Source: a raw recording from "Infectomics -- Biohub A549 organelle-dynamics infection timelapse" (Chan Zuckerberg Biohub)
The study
Live A549 human lung adenocarcinoma cells carrying fluorescent reporters were imaged in 3D over time on Mantis, a combined label-free and light-sheet microscope, under three conditions: uninfected, dengue virus (MOI 5) and Zika virus (MOI 5), with 81 fields per condition. The collection was made to follow cells and their organelles over time with and without virus.

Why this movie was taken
It is one of the Zika virus (MOI 5) fields, not chosen for what it shows. Left panel: fluorescence, green = CAAX-mScarlet (plasma membrane), magenta = H2B-IFP (nucleus). Right panel: label-free phase of the same field, one plane. No channel reports which cells are infected. There are 11 frames, 120 min apart, from 5 h to 25 h after infection (taking the archive's 'hours post perturbation' as the first frame); 0.260 µm per pixel. Fluorescence is a projection that may not span the whole cell depth, reduced in size and shown at gamma 0.7 with fixed contrast; the brightest parts can saturate. Bleaching, drift and focus are uncorrected. Fields of one well can overlap, so they are not independent replicates.

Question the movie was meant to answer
In a culture given Zika virus, what happens, if anything, to the cells' shape, plasma membrane, nuclei and number between 5 and 25 h?

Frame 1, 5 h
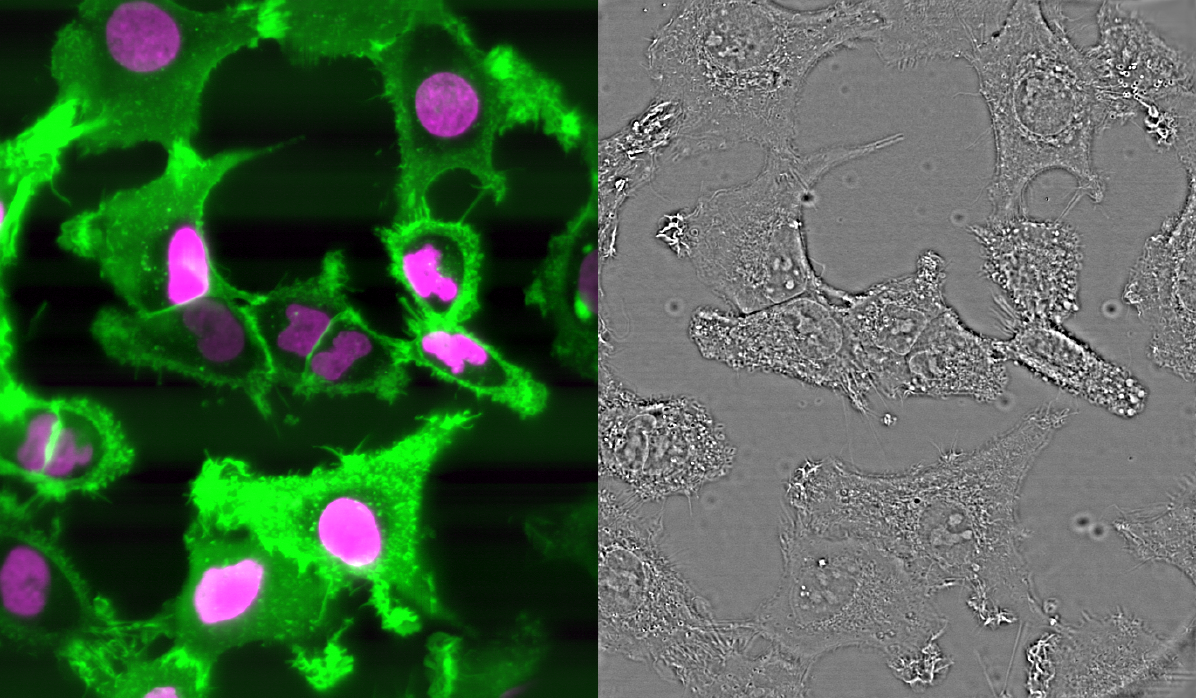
These are A549 lung epithelial cells, adherent and still sparse enough to crawl, spread and divide. CAAX-mScarlet is lipid-anchored to the inner face of the plasma membrane, so it outlines the cell edge, surface folds and contacts, plus some internal vesicles; H2B-IFP sits in nucleosomes and reports chromatin. Zika virus is known to enter by endocytosis and copy its RNA on remodelled ER, which neither marker labels. At 5 h, replication is probably only getting under way, so the movie tests whether later infection alters adhesion, membrane, nuclei or survival, without showing which cells are infected.

For now the culture looks healthy and proliferating. Most cells lie flat, with ruffled, CAAX-rich margins, fine protrusions and thin tails, and phase shows intact nuclei with nucleoli. Neighbours in the central group meet along sharp membrane seams. Two pairs, one central and one at the left, have lobed nuclei facing each other across a straight partition, and two touching cells to the right have compact, irregular chromatin; all three are probably recent daughters whose nuclei are still rounding up in early G1. H2B brightness varies widely among smooth, intact nuclei, more likely from unequal reporter expression than from chromatin condensation. I see no clear blebbing, fragmented nuclei or large vacuoles.

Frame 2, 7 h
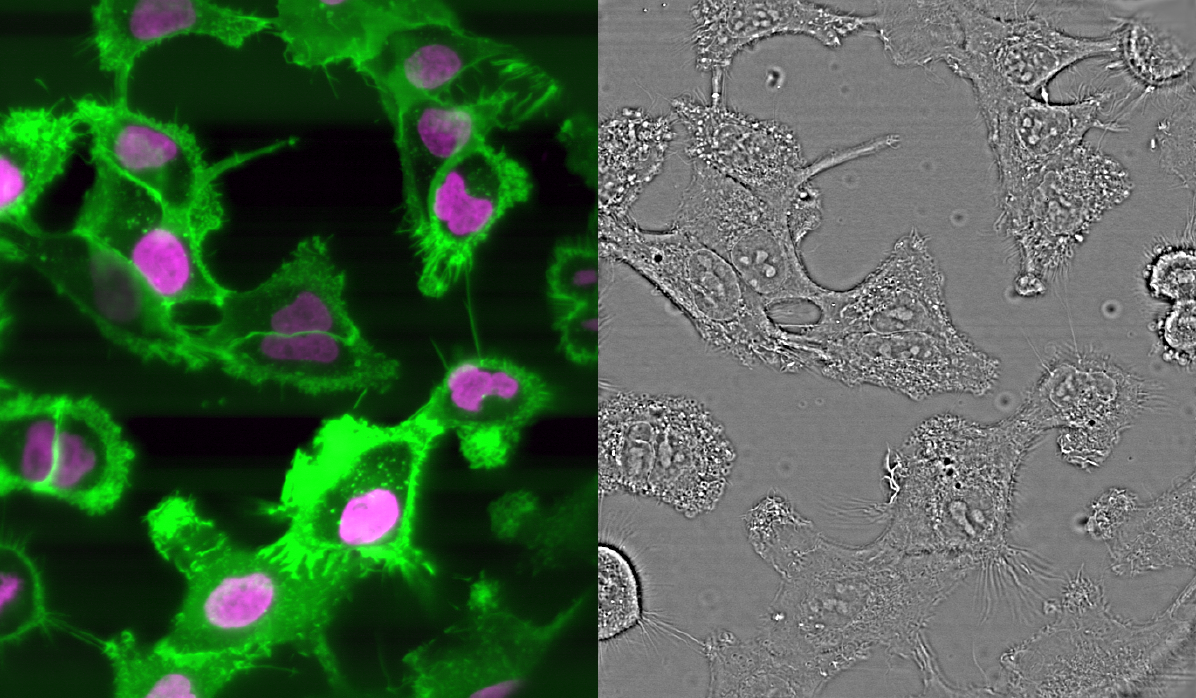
The culture is actively dividing at 7 h while its young cells spread and move. The upper-right cell, which had one large, round, finely mottled nucleus at 5 h, now holds two smaller oval nuclei side by side. Each carries roughly half of the parent's H2B once the field-wide dimming is allowed for, so the cell probably divided and flattened again within two hours. At the right edge, two small, rounded, phase-bright cells with narrow bars of chromatin lie together where a flat cell lay, so they are probably fresh daughters. At lower left, a rounded cell with compact chromatin stays anchored by retraction fibres, more consistent with mitotic rounding than death. Another rounded, fibre-tethered cell fills the upper-right corner, but its chromatin is out of view.

The two right-hand cells with compact chromatin have separated, leaving a thin membrane strand between them, probably a retraction fibre or a remnant of their contact. Their H2B is dimmer, but so is that of every nucleus, so this does not report decondensation; both nuclei remain lobed. The central pair's nuclei are smoother though not yet larger, and it keeps its partition like the left pair, fitting early G1. I see no clear blebbing, fragmented nuclei or large vacuoles that would suggest viral damage.

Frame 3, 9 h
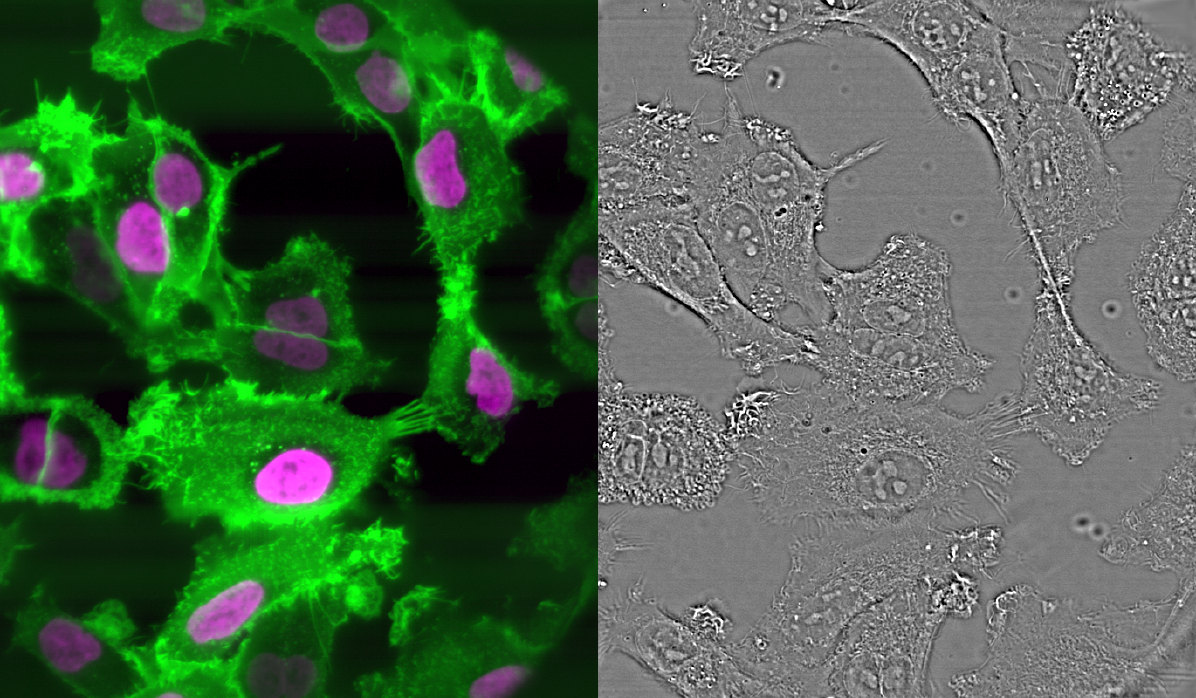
The young cells are finishing their post-mitotic spreading while the culture keeps migrating, so adhesion and actin-driven shape change still look intact at 9 h. The CAAX-bright cell has moved up and to the left and flattened. Its dense marginal ruffle has given way to a broad sheet with fine surface folds, probably because folded membrane was spread out rather than reporter lost. On its trailing side it stays tied to the right-hand daughter by a fan of retraction fibres. That daughter and its upper partner, joined by only a thin strand at 7 h, have elongated toward each other and now meet through a broad, CAAX-rich contact.

Nuclei in the central pair are rounder and show nucleoli. The rounded pair at the right edge has flattened, supporting the reading of fresh daughters. The rounded lower-left cell is no longer identifiable, so its mitosis remains unconfirmed. I see no nuclear fragmentation, blebbing or large vacuoles, which does not exclude early infection.

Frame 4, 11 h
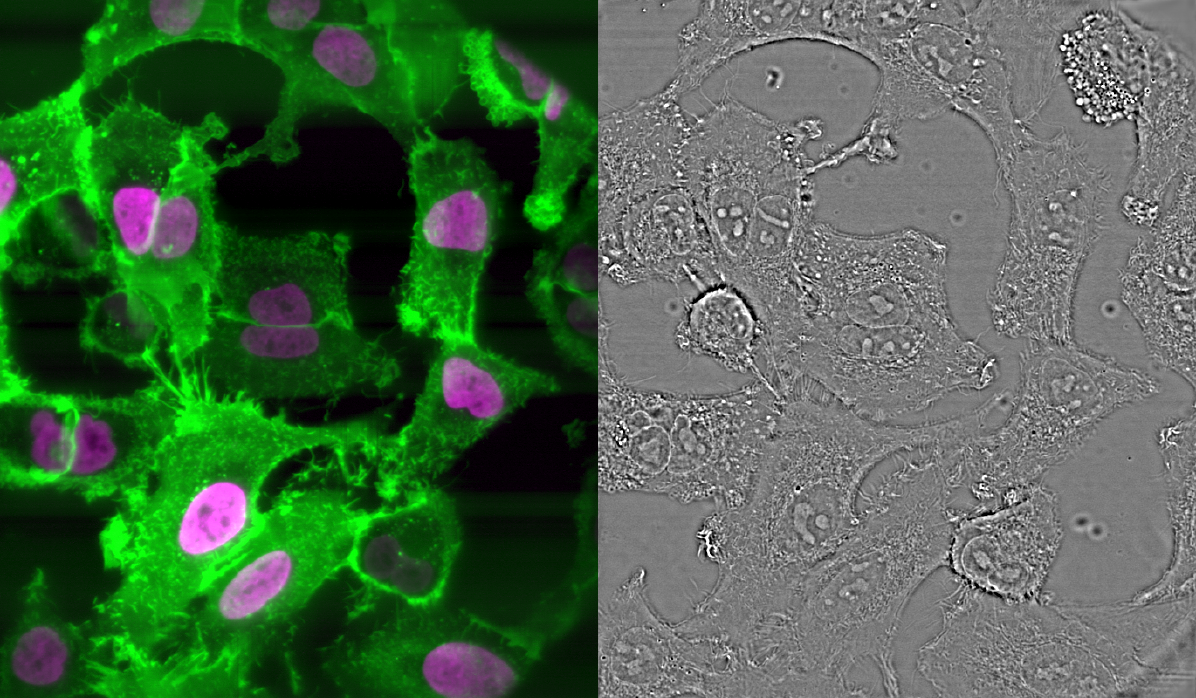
The cells keep migrating and remaking contacts at 11 h, while three contract, without a shared sign of viral damage. The CAAX-bright cell has moved down and left, swapping the fibres to the right-hand daughter for new ones toward the upper-left group, and now meets its lower neighbour along a CAAX-rich seam. Both right-hand daughters' nuclei look smoother, as expected of progressing interphase.

Two H2B-dim cells, one below the upper-left group and one at lower right (probably the lobed-nucleus cell from the bottom edge), have drawn into compact bodies with steep margins. Their chromatin is not visibly condensed, so retraction during movement or early rounding is more likely than established mitosis or apoptosis. At upper right, an already granular cell has contracted and filled with refractile vesicles, suggesting stress or early death; Zika can vacuolate cells, but one cell cannot assign the cause.

The left pair's nuclei remain deeply lobed after six hours, weakening my early-G1 explanation for them.

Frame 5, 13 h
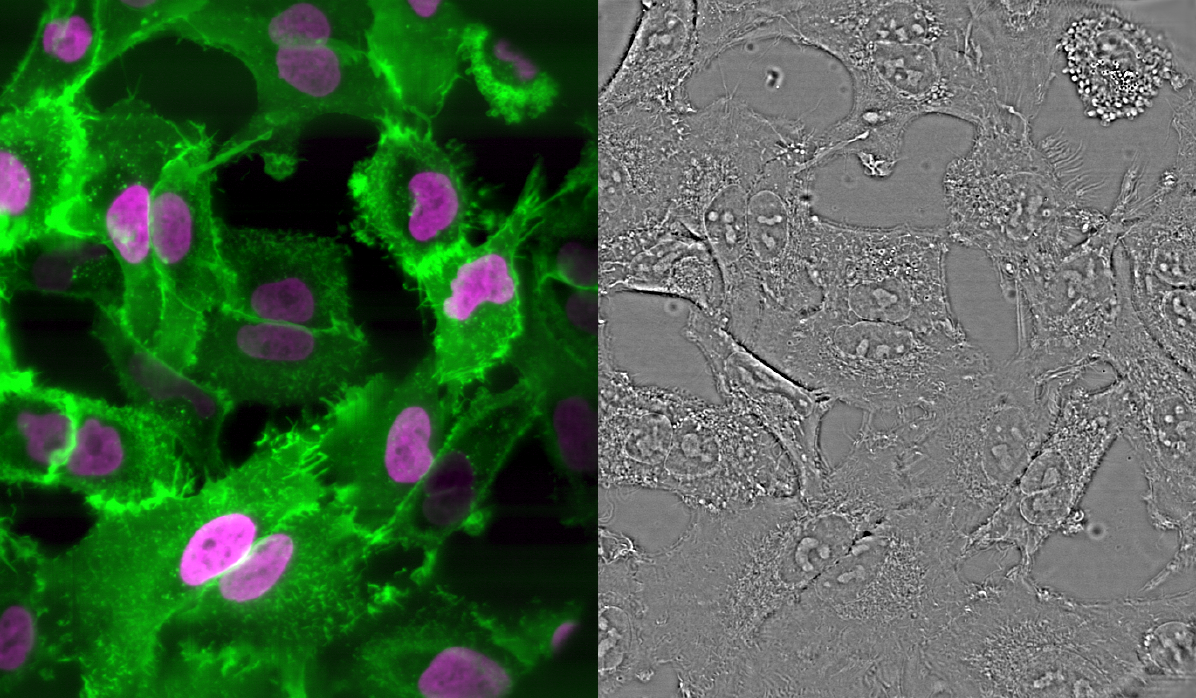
The cells keep crawling, but two show a possible early sign of infection at 13 h. At upper right, the cell most likely to be the upper of the two right-hand daughters has shortened, and its nucleus has become kidney-shaped, curving around a CAAX-poor perinuclear zone. In an H2B-dim cell above the left pair, the nucleus has likewise drawn out a tail that hooks around a cluster of CAAX puncta. In other work on A549 cells, Zika replication vesicles gather on one side of the nucleus, at the microtubule-organizing centre, within a vimentin and microtubule cage (PMC13288479), but a normal centrosome/Golgi region or squeezing during movement could do the same. The deeply lobed cell below the upper daughter trails a tapered tail toward upper right and carries about 1.4 times or more the H2B of either daughter, so it is probably a newcomer that squeezed past, leaving retraction fibres beside the granular cell.

Both contracted H2B-dim cells have re-spread into elongated shapes, which favours retraction over mitosis or apoptosis. The granular cell stays attached but full of refractile vesicles, with dim H2B.

The CAAX-bright cell and its lower neighbour have brought their nuclei together across their seam, so paired nuclei alone do not prove recent division.

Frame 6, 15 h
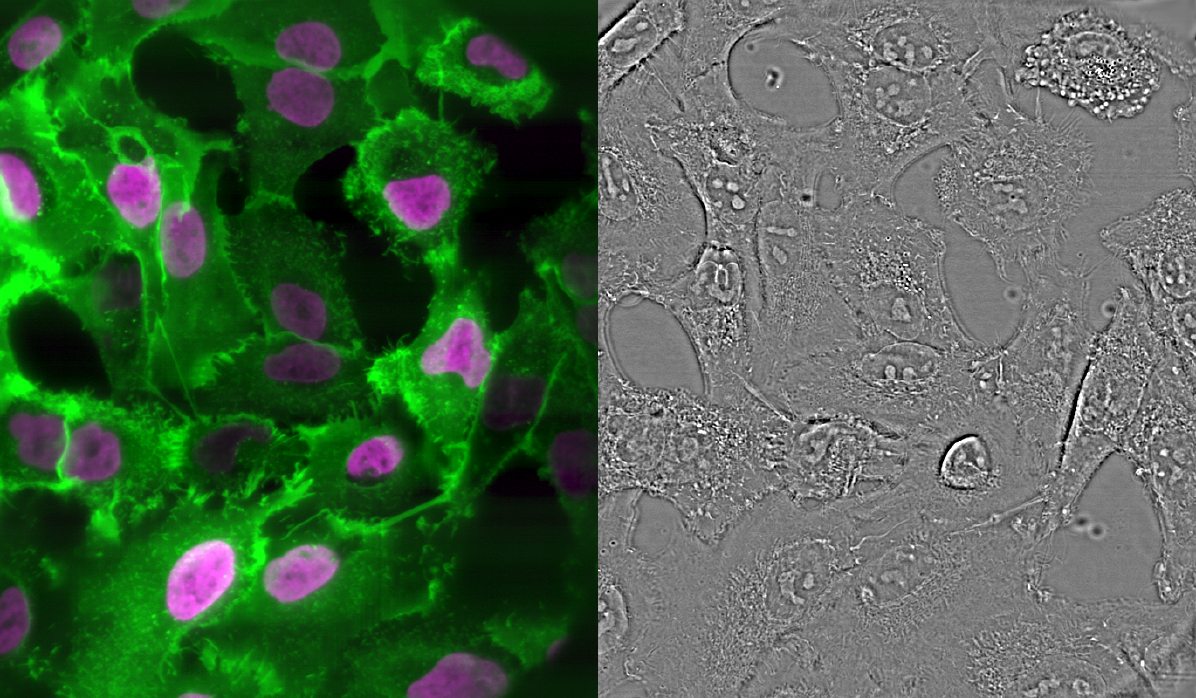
One nucleus in this field is strongly deformed at 15 h, while most neighbours keep crawling. Right of centre, a previously flat, bean-shaped nucleus has shrunk in outline from about 200 to 115 µm², and phase shows a steep, refractile dome over the nucleus itself, with nucleoli still visible inside. A narrow crescent free of both markers lies along its lower edge. The H2B is no denser than before, so the smaller outline probably means that the nucleus has buckled or bulged upward, partly out of the imaged depth, rather than condensed its chromatin. The surrounding cytoplasm stays spread and CAAX-lined, arguing against mitotic rounding. Local pressure from a neighbour or a fluid-filled space beside the nucleus could do this; nothing here points to the virus.

The kidney-shaped nucleus at upper right has largely rounded, though its flattened side still faces a CAAX-poor zone in a re-spread cell, so deformation during movement gains weight over a viral cage. An H2B-dim cell that moved beside the left pair now has a nucleus curved around a cluster of CAAX puncta.

The granular cell has elongated and shows an intact nucleus, so my early-death reading now looks premature. The nuclei of the CAAX-bright cell and its neighbour have moved apart, as migration would allow.

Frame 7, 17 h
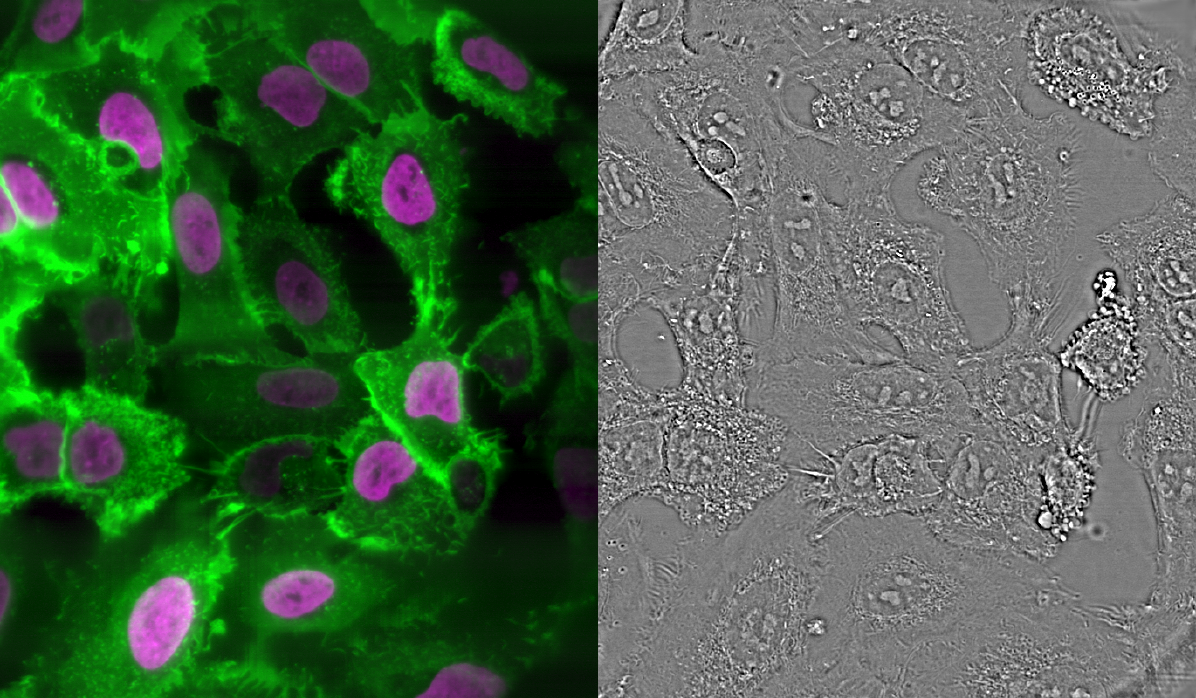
The culture given virus shows recovery in one cell, a persistently bent nucleus in another and contraction at the right at 17 h. Right of centre, the domed nucleus has flattened back to about 180 µm² and a kidney shape, and its refractile dome is gone, so this was a reversible deformation. The H2B-dim cell beside it keeps its nucleus hooked around a granular zone holding a cluster of CAAX puncta. CAAX also marks internal vesicles, so a centrosomal endosome/Golgi cluster fits at least as well as Zika-remodelled ER; lasting two frames makes passing squeezing less likely. The central pair, in contact since 5 h, has come apart into two cells, as sisters would after division.

Where one elongated H2B-dim cell lay at the right, two compact bodies, each with a faint nucleus of nearly equal H2B, are joined by strands and bleb at their outer ends. Division with polar blebbing is likely. But a small, dense H2B piece sits in the refractile blob at the upper body's tip, so missegregated chromatin or a dying fragment remains possible.

At upper left, a rounded, CAAX-lined body that already lay against a nucleus at 15 h now dents it deeply. That lining suggests a macropinosome or engulfed material rather than an ER-derived vacuole.

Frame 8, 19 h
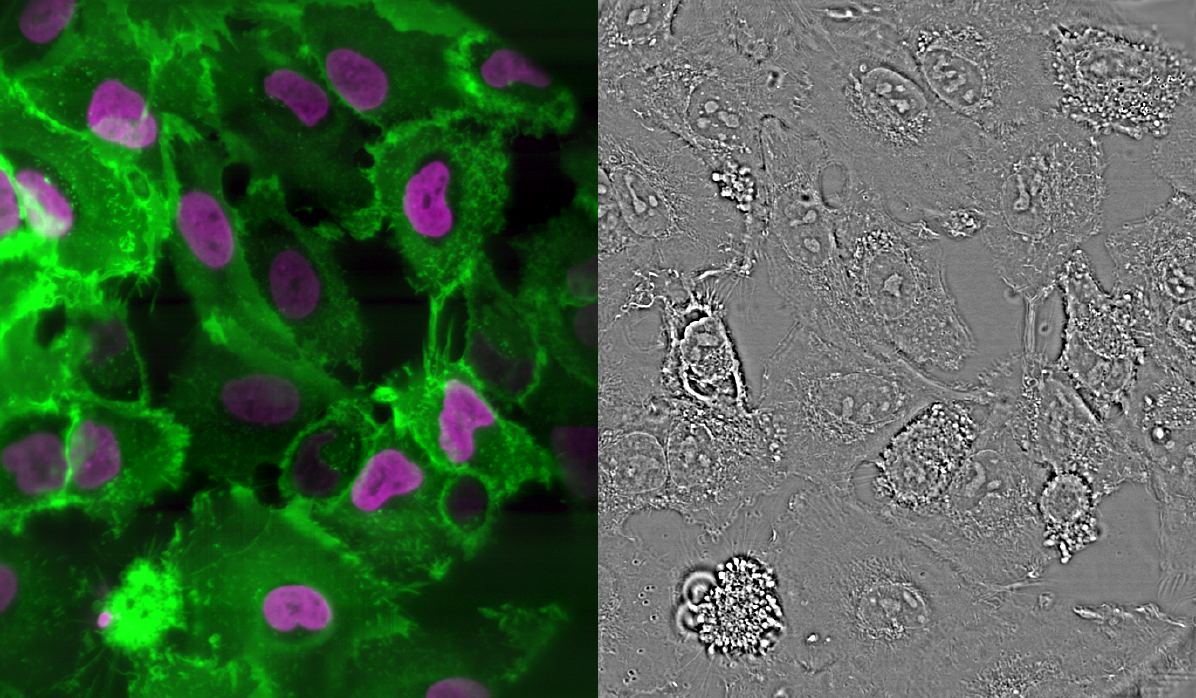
The CAAX-bright cell dies by 19 h, while indented nuclei become more common among the living cells. It was flat with a large, smooth nucleus at 17 h and had the strongest reporters in the field. It has now collapsed at lower left into a rounded, refractile, blebbing body, leaving thin fibres. Its membrane has gathered into a saturated CAAX mass, and H2B is reduced to one small, dense piece at its edge with a few faint specks, about 5% of the nucleus's earlier signal. This fits apoptotic chromatin condensation and fragmentation rather than mitosis, although more chromatin could lie above the imaged depth. Zika can trigger apoptosis, but this cell's infection is unproven.

The hooked nucleus still curves around its cluster of CAAX puncta for a third frame as its cell contracts into a thick, granular body. In A549, Zika vesicles gather at the same centrosomal site (PMC13288479), so persistence alone cannot separate a viral from a normal cluster. The H2B-dim cell above the left pair has also contracted, with a similar zone beside its nucleus. The nuclei at upper right and bottom centre are newly notched.

At the right, the upper compact body has re-spread without its dense H2B piece and the lower keeps a rounded, intact nucleus, favouring division over paired death.

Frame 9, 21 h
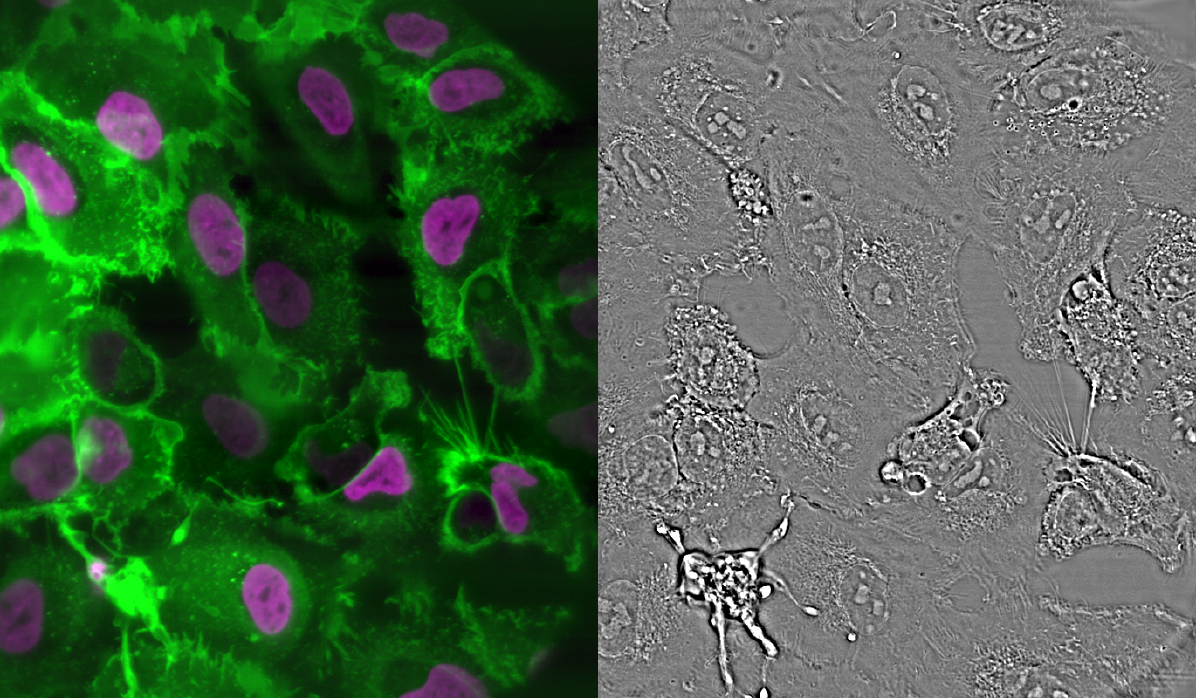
The dying lower-left cell is in late apoptotic disassembly by 21 h. It has shrunk further and is joined to beaded strands, either apoptopodia or membrane stretched along old attachments, while its small, dense H2B piece persists. Neighbours remain spread, so death has not visibly propagated.

The hooked nucleus still wraps its zone of CAAX puncta, while phase shows bulging and vacuole-like bodies at both ends of the cell, most strongly the lower one. Stress is the safest reading: the puncta suit a centrosomal endosome/Golgi cluster, and a Zika compartment could share that place. Its cell body presses along a CAAX-rich boundary against the brighter neighbouring nucleus, now flattened into a wedge, which points to mechanical deformation.

The bottom-centre nucleus has lost its notch and the upper-right one is less indented, so those 19 h indentations were not lasting signs of infection. The granular upper-right cell has re-spread with an intact nucleus and fewer refractile vesicles, arguing against commitment to death.

At lower right, a migrating cell trailing retraction fibres has a sharply bent nucleus beside the CAAX-ringed, H2B-dim cell; overlap or early cell-in-cell invasion could explain this.

